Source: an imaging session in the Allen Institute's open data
# VIP cells in visual cortex favour two pictures, fall silent when the mouse stops to lick and fire after eye movements

VIP interneurons of the visual cortex are best known as the cells that switch on when a mouse runs. In the mouse described here, running explained only part of their behaviour. They were only weakly active through minutes of fast running in front of a gray screen. An hour later, before the same screen and at half the speed, they were more than three times as active.

In between, during a visual task, they moved as a group. Two of eight pictures held the population at almost twice the level that the others did, an advantage that shrank over the hour. Stopping to lick cut their firing, and a pause to drink kept them quiet for seconds. And the mouse's own eye movements drove them at least as strongly as the picture changes it had been trained to report.

## The cells and the experiment

VIP cells are inhibitory neurons named for vasoactive intestinal peptide. Other work has shown that they mainly inhibit somatostatin interneurons, which inhibit them in return and also inhibit the dendrites of excitatory cells. Active VIP cells are therefore thought to loosen a brake on the cortex. Only VIP cells were recorded here, so anything said about their partners is inference.

The recording comes from the Allen Institute's Visual Behavior project. A five-month-old female mouse, head-fixed on a running disc, carried the calcium indicator GCaMP6f in her VIP cells. One plane in layer 2/3 of primary visual cortex, 175 µm deep, was imaged 31 times a second for 75 minutes. It held 26 cells, several so dim that they may be branches or cells just outside the plane. One turned about eight times brighter near the end and stayed so, possibly from calcium overload, and is left out.

A natural picture flashed for 0.25 seconds every 0.75 seconds, with gray in between. After a series of repeats, typically lasting 14 seconds, the picture changed, and a lick within 0.75 seconds earned water. Licking early postponed the change. A few repeats were left out at random. Five minutes of gray came before and after the hour-long task, and ten showings of a 30-second film closed the session. The eight pictures were not those she had been trained on, but she had met them in six earlier sessions.

She ran most of the time and braked to lick. She licked within 1.25 seconds of 164 of 184 changes, but only 74 licks came in time. She also licked within that interval after 16 of 27 sham changes, when a change was due but the picture stayed the same, so she was partly guessing from elapsed time.

"Activity" below means fluorescence as a percentage above a cell's resting level, averaged over the 25 cells unless stated. Differences are in percentage points. "Inferred firing" is an estimate of spiking with the indicator's slow decay removed. Error bars and shaded bands show standard errors. The pictures are numbered from most to least effective.

## Two pictures lift nearly the whole population

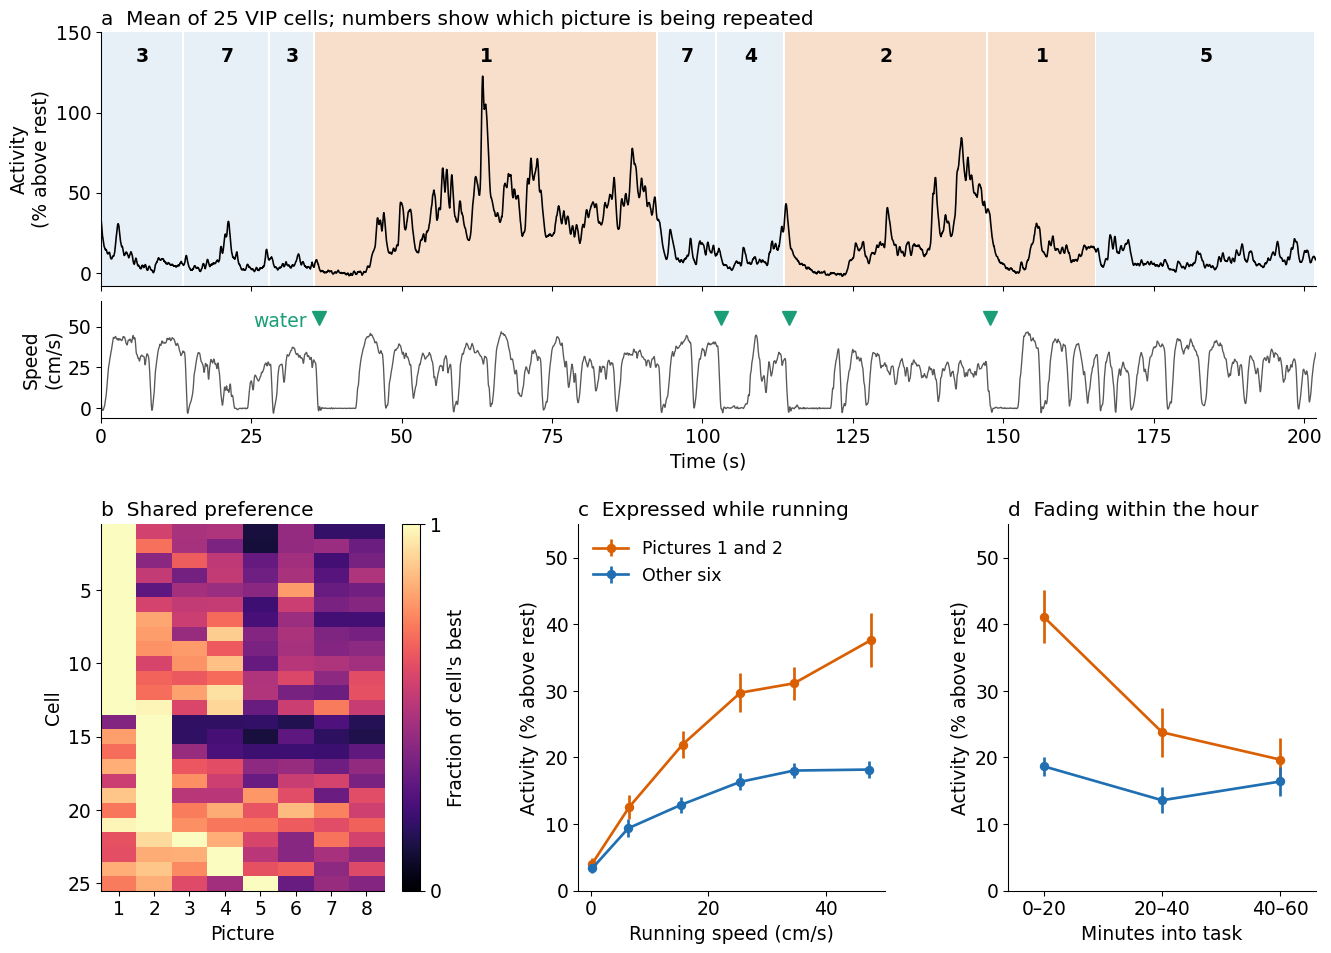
Once a picture had been repeating for a few seconds, the cells settled at a level that depended on which picture it was. Activity averaged 30% during pictures 1 and 2 (47 series) and 16% during the other six (143 series). The typical cell was 1.6 times as active, and four strongly responding cells supplied about half of the difference.

In 21 of 25 cells the level varied reliably with the picture. The cells did not divide the pictures among themselves: 13 were most active during picture 1 and 8 during picture 2. The level still varied widely from one series to the next, and the picture accounted for 17% of that variance.

The elevation bridged the gray gaps. In the last quarter-second before the next flash, inferred firing was 2.3 times higher for the two favoured pictures, which argues against lingering indicator as the whole explanation. The cells did not tire within a series, either. With the mouse running, activity for these pictures was 34% over flashes six to ten and 38% beyond the twentieth.

Running speed and pupil size did not differ reliably between pictures. The effect was almost unchanged after allowing for both, and for licking, gaze and brain movement. It persisted in 20 cells when all the glow from surrounding tissue was subtracted.

The preference did depend on what the mouse was doing. Above 20 cm/s, the favoured pictures gave 35% and the others 18%. When she stood still, nearly always to lick or drink, they gave 4% and 3%.

The likeliest cause is the content of the pictures. Cells this close together look at much the same part of the screen, and VIP cells are known to favour low contrast and to be suppressed by high contrast (Millman et al., 2020, eLife). Pictures 1 and 2 may have put a suitable patch in that place. The pictures were not available to check, so this is a guess. Whatever its cause, the result suggests that this patch of cortex receives a different amount of disinhibition for different scenes.

## The advantage shrinks over the hour

The cells' response to a series of picture 1 or 2 fell from 41% in the first twenty minutes to 24% in the second and 20% in the last. Their response to the other six stayed near where it began, at 19%, 14% and 16%.

The mouse slowed over the hour, and later series of the favoured pictures more often began with a drink, but the decline survived both. Over the time she spent running, at least ten seconds after water, the favoured pictures fell from 42% to 31%, while the others went from 21% to 19%. By this measure, which gives long series more weight, the advantage was halved but not lost. Bleaching or loss of focus is an unlikely cause, since the cells became very active again when the task ended.

The film brought a faster decline. Activity was 50% during its first showing and averaged 14% over the last five, although the mouse kept running fast and her pupil stayed wide. Part of that fall may be the tail of the high activity that preceded the film.

VIP cells are known to respond more to novel pictures than to familiar ones (Garrett et al., 2020, eLife). Here a strong response was present at the start of the seventh session with these pictures and then declined. One possibility is a habituation that builds over tens of minutes and partly recovers between sessions. Growing satiety, or slow drift of the gaze, could also contribute.

## Flashes suppress some cells and drive others, and a third of the cells do both

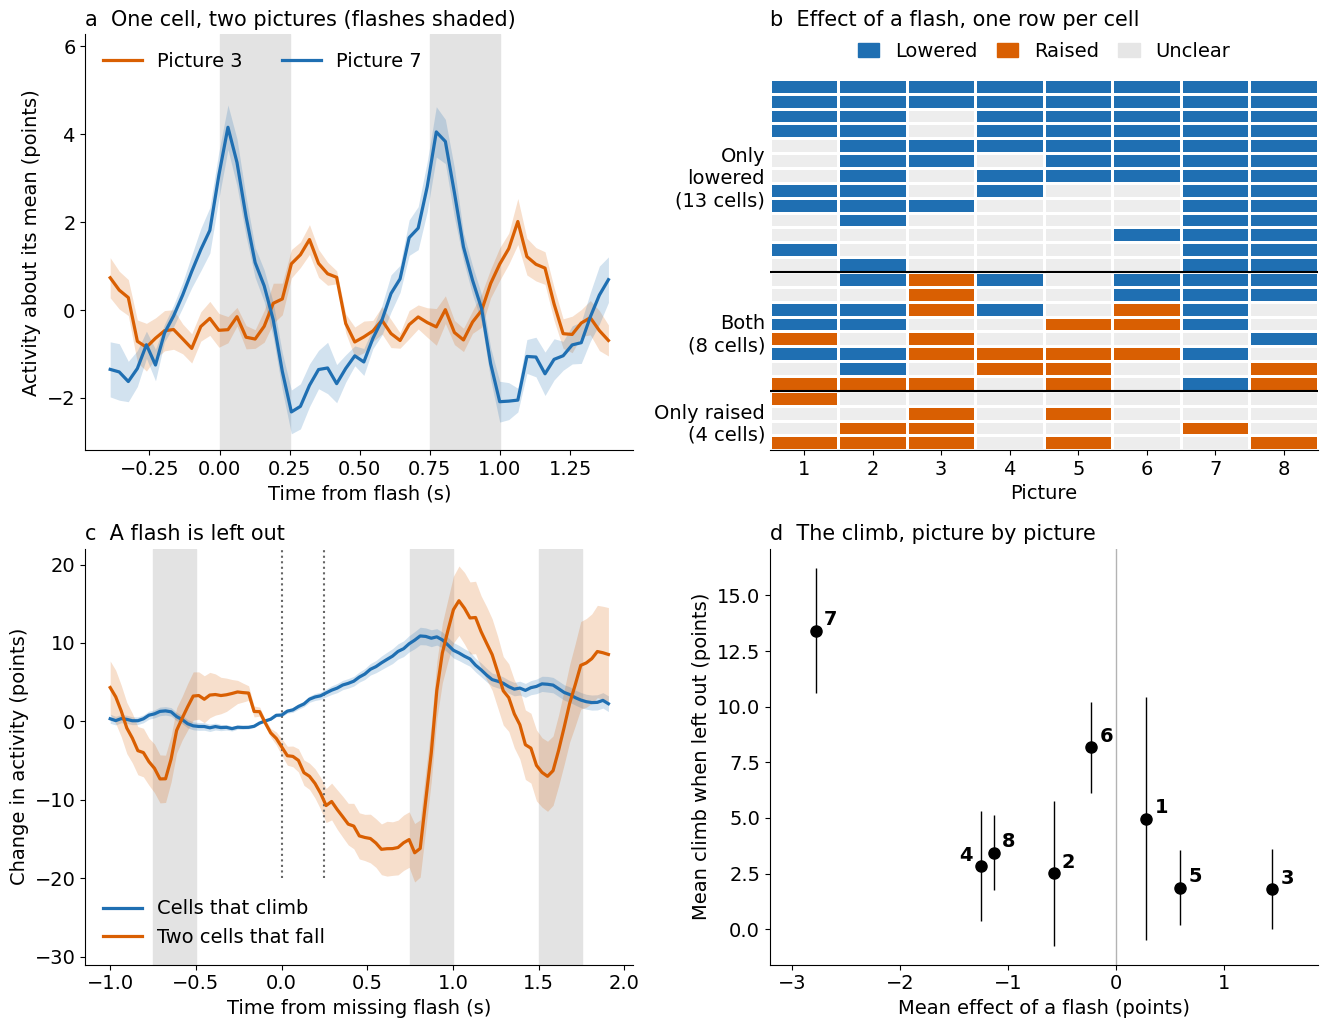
Garrett and colleagues described two modes of VIP activity. Novel pictures drive the cells. Familiar pictures suppress them, and activity ramps up in the gaps. At this intermediate stage of experience, both patterns were present in the same session, and suppression was the commoner.

Most cells kept to one mode. Just after a flash, 13 cells were only ever lowered and four only ever raised. The other eight were raised by one picture and lowered by another, although these counts shift with the moment examined. A cell's overall tendency accounted for 46% of the variation in flash responses, and a picture's for 7%.

Pictures did tilt the balance. A flash of picture 7 lowered activity in 19 cells and raised it in one. A flash of picture 3 raised it in nine and lowered it in five. The pattern across cells and pictures repeated between the two halves of the task (rank correlation 0.63).

These ripples were mostly a few points in size, and their sign did not predict the sustained level. Picture 2 kept the population high, yet its flashes lowered 16 cells. Those cells did their rising after the picture had gone.

A plausible mechanism is that every picture both excites VIP cells and recruits inhibition onto them, perhaps from somatostatin cells. The balance would differ from cell to cell and, in some cells, from picture to picture. Experience may shift that balance, but it had not put these cells into a single mode.

## A missing flash prolongs what the cells were already doing

When a flash was left out, 16 cells climbed, by 9 points on average over 156 omissions. The climb had begun before the flash was due. It passed through that moment with no visible step and ended just after the next picture appeared. Two cells, both strongly driven by pictures, instead sank by 16 points.

The cells that flashes suppressed most were those that climbed most (rank correlation 0.64). Pictures hinted at the same rule. The population climbed 13 points when the suppressive picture 7 was withheld, and about 2 points for picture 3. With only about 20 omissions per picture, that difference is tentative, and it was no longer reliable after allowing for running, pupil and starting level.

Recovery from the last flash's inhibition would produce such a climb without any signal that a prediction had failed. Electrical recordings in the same task likewise show visual cortical neurons ramping straight through omissions (Nitzan and Buzsáki, 2025, Science Advances). A slowly growing expectation would look similar, however, and cannot be excluded.

## A change brings a burst, and stopping to lick brings silence

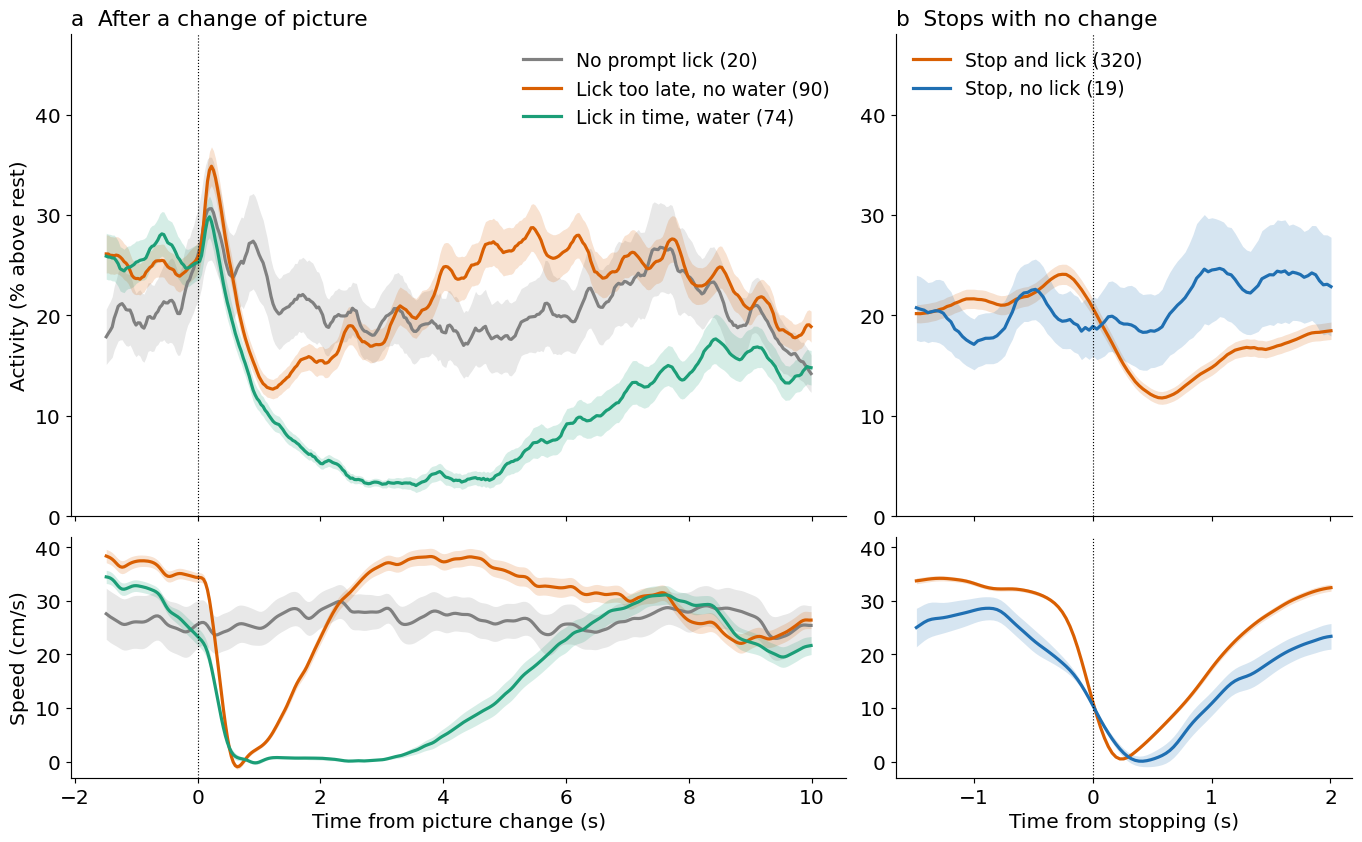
A change of picture excited 23 of the 25 cells, or 16 with all the surrounding glow subtracted. Activity rose by 6.3 points, against 0.9 for a repeat, and peaked at about 0.2 seconds. The burst depended on the incoming picture, ranging from 2 points for picture 6 to 16 for picture 1. It did not require a response: on the 20 changes that drew no prompt lick it was 5.6 points. It was smaller before timely licks than before late ones (3.6 against 8.6 points), perhaps because she had often begun braking already.

What followed depended on the mouse. When she braked to lick, inferred firing dropped to about a tenth of its earlier value, whether or not water came. Most of the drop had happened by 0.35 seconds, while she was still moving and usually before her first lick. When she ran on, firing stayed near its earlier level.

Water lengthened the pause, and the quiet with it. She typically set off again 1.6 seconds after the change if her lick had come too late, and 5.6 seconds after it if she had drunk. Between two and five seconds, activity was back at 21% following an unrewarded lick, with the mouse running at 35 cm/s. Following water, with the mouse mostly standing, it was 4%, down from 26% before the change. Twenty-three cells fell during drinking and none rose. No cell showed a brief response to the water itself. Nor did the silence need water: six long standstills without a reward brought activity to about 3%.

After a drink, the cells were slower to restart than the legs. At 6.5 to 9 seconds she was running equally fast after both outcomes, yet activity was 12% after water and 23% after none. She had only just set off after water, however, and her pupil was still smaller. Two to three seconds into the new run, inferred firing was about the same after both outcomes.

Stopping may not be the whole cause. Activity fell by 9 points at 320 stops to lick that were unrelated to a change, and on average not at all at 19 stops without a lick. Those few stops were gentler, though, half occurred outside the task, and half coincided with an eye movement.

This silence contrasts with a report that reward activates most VIP cells across the cortex, including visual cortex, in mice learning an auditory task (Szadai et al., 2022, eLife). For this practised runner, water meant stopping, and her pupil narrowed by about 6%. Her VIP cells probably lost the arousal-related drive, often attributed to acetylcholine, that accompanies running. They may follow the change of state that a reward brings more closely than the reward itself.

## Eye movements recruit the cells, even on a blank screen

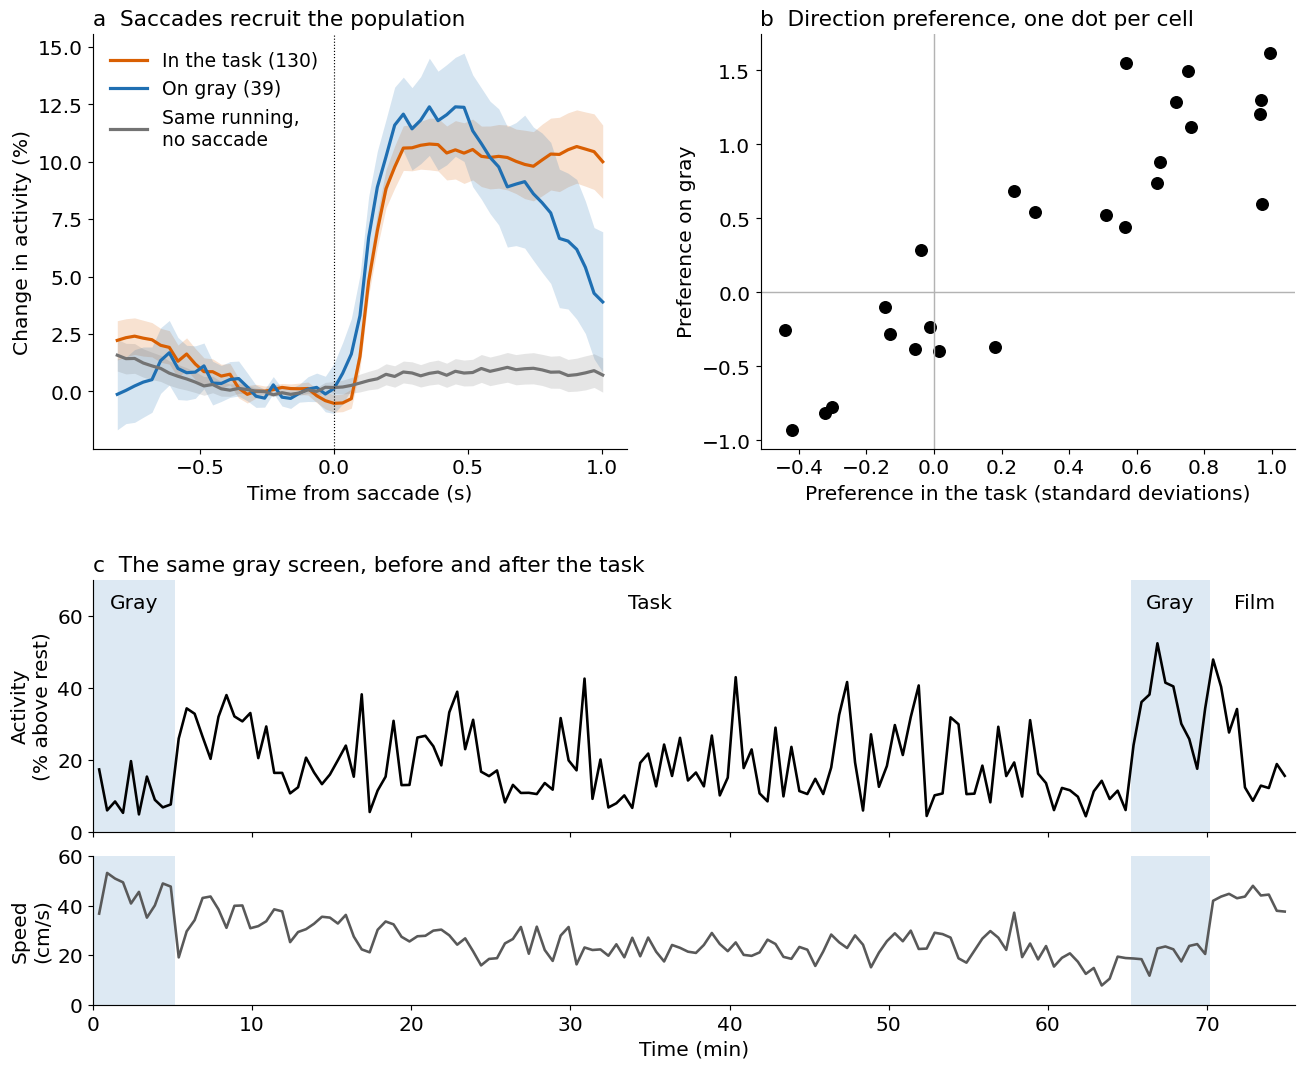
The mouse made 187 clearly measurable saccades, the rapid jumps of the eye. About 0.1 seconds after a saccade the population rose steeply, by 9.5 points on average, and 22 of 25 cells took part. Thirteen of the session's 20 largest population bursts came within five seconds after a saccade, where chance would give five or fewer.

The response did not need a picture. It was 9.5 points during the task and 11 points on the gray screen. Moments with the same pattern of running but no saccade gave only 0.4 and 1.8 points. Saccades with no licking, no change of speed or no measurable shift of the brain each still gave 8 to 9 points.

The cells also distinguished direction. The eye typically jumped away from its usual position and then jumped back. Thirteen cells responded more to the outward direction and three to the return. Their preferences during the task closely matched those on gray (correlation 0.89). The population pattern seen during the task identified the direction of 38 of the 39 saccades made on gray. Outward saccades tended to occur at a standstill and returns during running, but 15 cells still distinguished them after allowing for speed and brain movement.

Neurons in mouse visual cortex are known to receive a direction-specific, non-visual saccade signal from the pulvinar nucleus of the thalamus (Miura and Scanziani, 2022, Nature). These VIP cells may receive it too, and could disinhibit the cortex just as a new view arrives. That signal begins just before the eye moves but peaks afterwards, so the timing of a calcium rise cannot separate it from a sensory response. The screen's edges sweeping across the retina, or an accompanying shift of posture, could also be responsible.

## The same gray screen, two different states

In the four minutes before the task, the mouse ran at 45 cm/s and activity averaged 10%. In the five minutes after it, she ran at 20 cm/s and activity averaged 35%. Twenty-four of 25 cells were more active the second time, although her pupil diameter differed by less than 1%. She made more saccades after the task, but away from saccades the contrast remained, at 9% against 31%. At matched speeds it was 15% against 35%, though she ran that slowly for only about half a minute before the task.

The rise followed the end of the flashes. Activity had averaged only 10% over the task's last five minutes. It began to climb about two seconds after the final picture, when she had also just resumed running. It peaked in the second minute and was still 28% in the fifth.

The cells that climbed most during a single omission rose furthest above their task level in this long gray period (rank correlation 0.62), as expected of cells that flashes hold down. The omission climb did not reliably predict which cells gained most from the first gray period to the second (0.31).

Why the two periods differed is therefore open. An hour of flashes may build up an excitatory drive that the flashes themselves hold in check, so that the cells rebound when they stop. Alternatively, the cells may register an unsettled state, once the task has vanished, that neither speed nor pupil reveals. The task ended only once, so this is a single observation.

## The cells fluctuate together with or without pictures

Every one of the 300 cell pairs was positively correlated during the task, with a mean of 0.37. The mean was 0.33 on gray before the task and 0.29 after it. In each period one shared fluctuation carried 35 to 41% of the variance. Pairs that were closely coupled during the task were also closely coupled on the gray screen afterwards (rank correlation 0.67).

Distance mattered little. Cells less than 75 µm apart correlated at 0.43 during the task, and cells more than 250 µm apart at 0.32. Even this slope became unreliable when all the surrounding glow was subtracted. The mean in the task then fell to 0.29, and the match between task and gray survived.

The cells' partnerships therefore seem to come from lasting shared inputs or connections that span the 400 µm field. Pictures, pauses and eye movements mostly raise or lower an ensemble that is already there. In this one mouse, stopping to lick or drink brought that ensemble close to silence, but running did not guarantee that it was strongly active. Its level depended on what she was looking at, how far the session had gone, and whether her eyes had just moved.

